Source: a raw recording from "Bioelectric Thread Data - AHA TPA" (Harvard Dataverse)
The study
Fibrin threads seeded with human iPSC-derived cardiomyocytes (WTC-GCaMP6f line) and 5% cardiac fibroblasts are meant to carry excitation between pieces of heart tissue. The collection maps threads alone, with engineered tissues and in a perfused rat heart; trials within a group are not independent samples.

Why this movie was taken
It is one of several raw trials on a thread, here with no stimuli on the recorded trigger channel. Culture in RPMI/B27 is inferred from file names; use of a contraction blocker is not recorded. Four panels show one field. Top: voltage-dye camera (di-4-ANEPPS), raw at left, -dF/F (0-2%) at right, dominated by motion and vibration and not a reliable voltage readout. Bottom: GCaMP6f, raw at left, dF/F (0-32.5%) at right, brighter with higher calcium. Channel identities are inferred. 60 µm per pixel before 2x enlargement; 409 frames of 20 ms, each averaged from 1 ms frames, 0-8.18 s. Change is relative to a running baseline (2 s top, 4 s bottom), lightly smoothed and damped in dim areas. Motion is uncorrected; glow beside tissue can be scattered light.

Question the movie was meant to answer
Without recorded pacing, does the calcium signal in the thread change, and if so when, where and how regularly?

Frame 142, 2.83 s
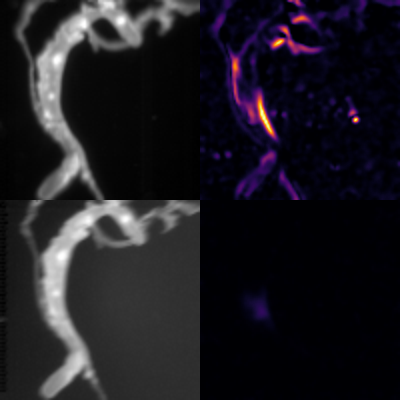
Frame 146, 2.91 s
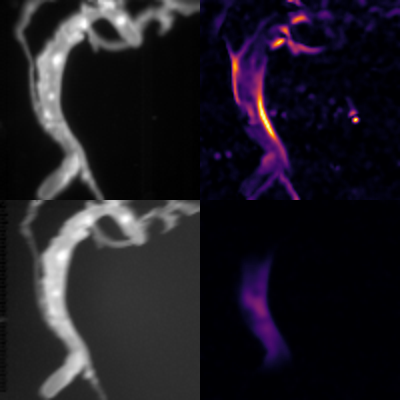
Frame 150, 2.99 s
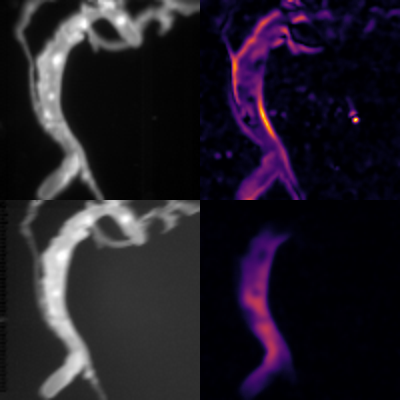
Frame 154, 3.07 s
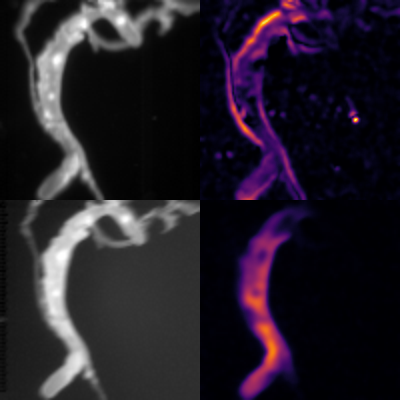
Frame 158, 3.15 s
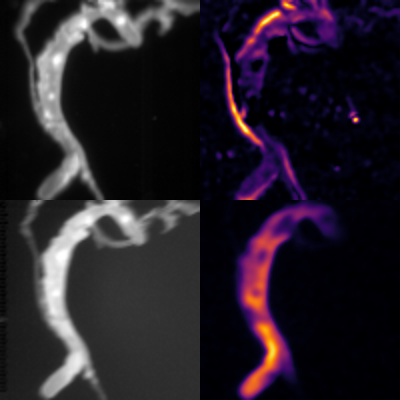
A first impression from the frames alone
The activation starts in a low-calcium waist that separates two strongly responding blocks of the thread. Seen: the first patch at 2.79-2.83 s lies on or at the border of a short stretch that stays dim at 3.25-3.53 s while tissue on both sides is bright. The same stretch goes dark first, by 3.65 s. The raw GCaMP6f image shows tissue continuing through it, so this is not a gap in the thread. The notes give about 15% dF/F there against about 40% in the branch, and report one neighbouring trial firing from the same spot and one with a delay of about 0.4 s below this stretch. Known: a pacemaker-like focus captures a tissue more easily when few well-polarised neighbours load it, and weak coupling or added fibroblasts both lower that load and make conduction fragile. Inference: the waist may serve as both the likeliest origin of beats and the likeliest site of block. Cells depolarised at rest would also give small transients.

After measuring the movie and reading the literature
Heart-thread beats can start in a weak stretch
In one lab-grown thread of human heart cells, two of four recorded spontaneous beats began in a half-millimetre stretch with an unusually small calcium signal, and in the other two, which began higher up, the wave slowed there, once by about a third of a second.

The claim about mechanism cannot be tested here: voltage is unusable, no tissue was stained, and each trial holds one beat. The prediction of paced block came out against it.

What is seen in this movie is clear. The beat begins in a stretch that responds weakly: 15.5% against almost 30% on either side, with the earliest activation at s45 by three thresholds and the first light there in frames 138-139. Its absolute change is the lowest of the thread. Thread width and motion do not explain it. It darkens first because it fired first.

The same place has the lowest absolute change in four of four unpaced movies. In the paced movies it is only a local low, and by fractional change a different spot is lowest in three of four unpaced movies. The beat starts there in two of four (003, 002) and 0.5-1 mm above in two (001, 000). That match is unlikely for a uniform origin over the whole thread (0.008), less so over the middle stretch (0.05), and the trials share one preparation.

When the beat starts above, the wave slows across the zone: 23.5 ms per pixel in 000 and 7.7 in 001, against about 4-5 elsewhere. In 002 and 003 transit is normal. Paced waves also show no net slowing, and beats lost at 2 Hz are not lost here. So the zone is a preferred but not exclusive origin, and a variable obstacle, never a complete block in six movies.

In trial 000 the zone responded least (5.9%), and its resting light fell by 4.1% before the beat, above every other position measured outside it (maximum 2.74%). Recovery from raised calcium or depolarisation would fit both. This rests on one trial; 001 and 002 have similar resting excess but different behaviour, and local dye or bleaching effects remain possible.

Could processing have produced it? Blur from bright neighbours supplies part of the zone's light, so its true amplitude is uncertain, and threshold times there are mixed. Lateral blur is 2-3 px, narrower than the 6 px edge along the thread in 000, so blur is not the whole account. Frames average 20 ms; the long delay is safe, small lags are not. The crop of eight seconds limits each trial to one beat.

The nearest work opened is a simulation of myofibroblast inserts that delay conduction. Pacemaker load and wandering leading sites are also known. The record reports none of this. What remains new is the pairing in one spot of one human thread. Long unpaced recordings, scoring origin, transit and resting calcium per beat, then staining, would decide.

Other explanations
1. Fixed low cardiomyocyte content or a fibroblast-rich bridge, with the pacemaker among nearby myocytes (about 28%). For: the place of the absolute minimum is fixed (4 of 4), and simulated myofibroblast inserts cause delay (PMC5081362). Against: fixed content alone does not give a waist amplitude of 5.9% in one trial and 13-15% in three.
2. The leading site wanders and meets the waist by chance (about 18%). For: it moved about 1 mm, 2 of 4 origins lie elsewhere, chance is 0.05 on the middle stretch, and translocation is known (PMC8920264). Against: two origins within 1-2 px of the minimum.
3. Optical overlap makes the dimness (about 4% as the whole account). For: mixing weights fitted in 000 assign 0.048-0.051 of 0.078-0.086 in the other trials to neighbours. Against: those weights absorb any real small response in 000, and the axial edge there is 6.1 px, against 2.0-2.9 px laterally, so not all of it is blur.
4. Motion: rejected (at most 0.08 px).

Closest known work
Nearest: PMC5081362 (passages opened), simulated myocyte strands joined by myofibroblast inserts. Same: local delay or block at an insert; high myofibroblast density gives very slow conduction and spontaneous activity. Differs: simulated rat strands, 18 and 67 ms for 0.72 and 1.2 mm. Left as new: one place in a human thread that is the origin in some trials and slows the wave in others.
PMC4244803 (opened): sinoatrial review; partial uncoupling protects a pacemaker from its load. Native node.
PMC6610482 (opened): human iPSC atrial-like isthmus with delay and 2:1 block at fast pacing; the spontaneous beat apparently entered from outside the field.
PMC8920264 (opened): pacemaker translocation in stem-cell cardiomyocyte monolayers; the passages read show no link to a weak zone.
PMC6004416 (opened): stem-cell cardiomyocytes on fibrin microthreads, 3.7-24 cm/s; delays between 2-3 regions, no origin map in the passages read.
PMC7770336 (abstract only): leading-site shifts in mammalian sinoatrial nodes.

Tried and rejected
- Dimness as a division artefact: rejected, absolute change is also lowest.
- Thinner segment: rejected. 'Waist' describes the signal, not the shape.
- Silent waist in 000 with only spilled light: not supported. The fitted light lagged the prediction (negative residual) and the axial edge is wider than lateral blur. It responded weakly and late.
- Extra delay at the lower edge in every unpaced trial: withdrawn as a net claim. A 60-73 ms step over 4 px exists in 001-003 (318 ms in 000), but in 002 and 003 the tissue just below lights almost together, so net transit is normal. From s45 in 003, 16 px takes 90 ms down and 86 ms up.
- Block when paced: not supported. At 1.6 Hz sampled positions follow 1:1; at 2 Hz all follow at 1 Hz, so beats are not dropped at the waist. Lag s48 to s40 is 54 and 82 ms, against 42 and 53 ms for s56 to s48, with no net slowing by s32.
- Failed local firings before the beat: none convincing.
- Voltage panel: not used, unreliable by its caption.

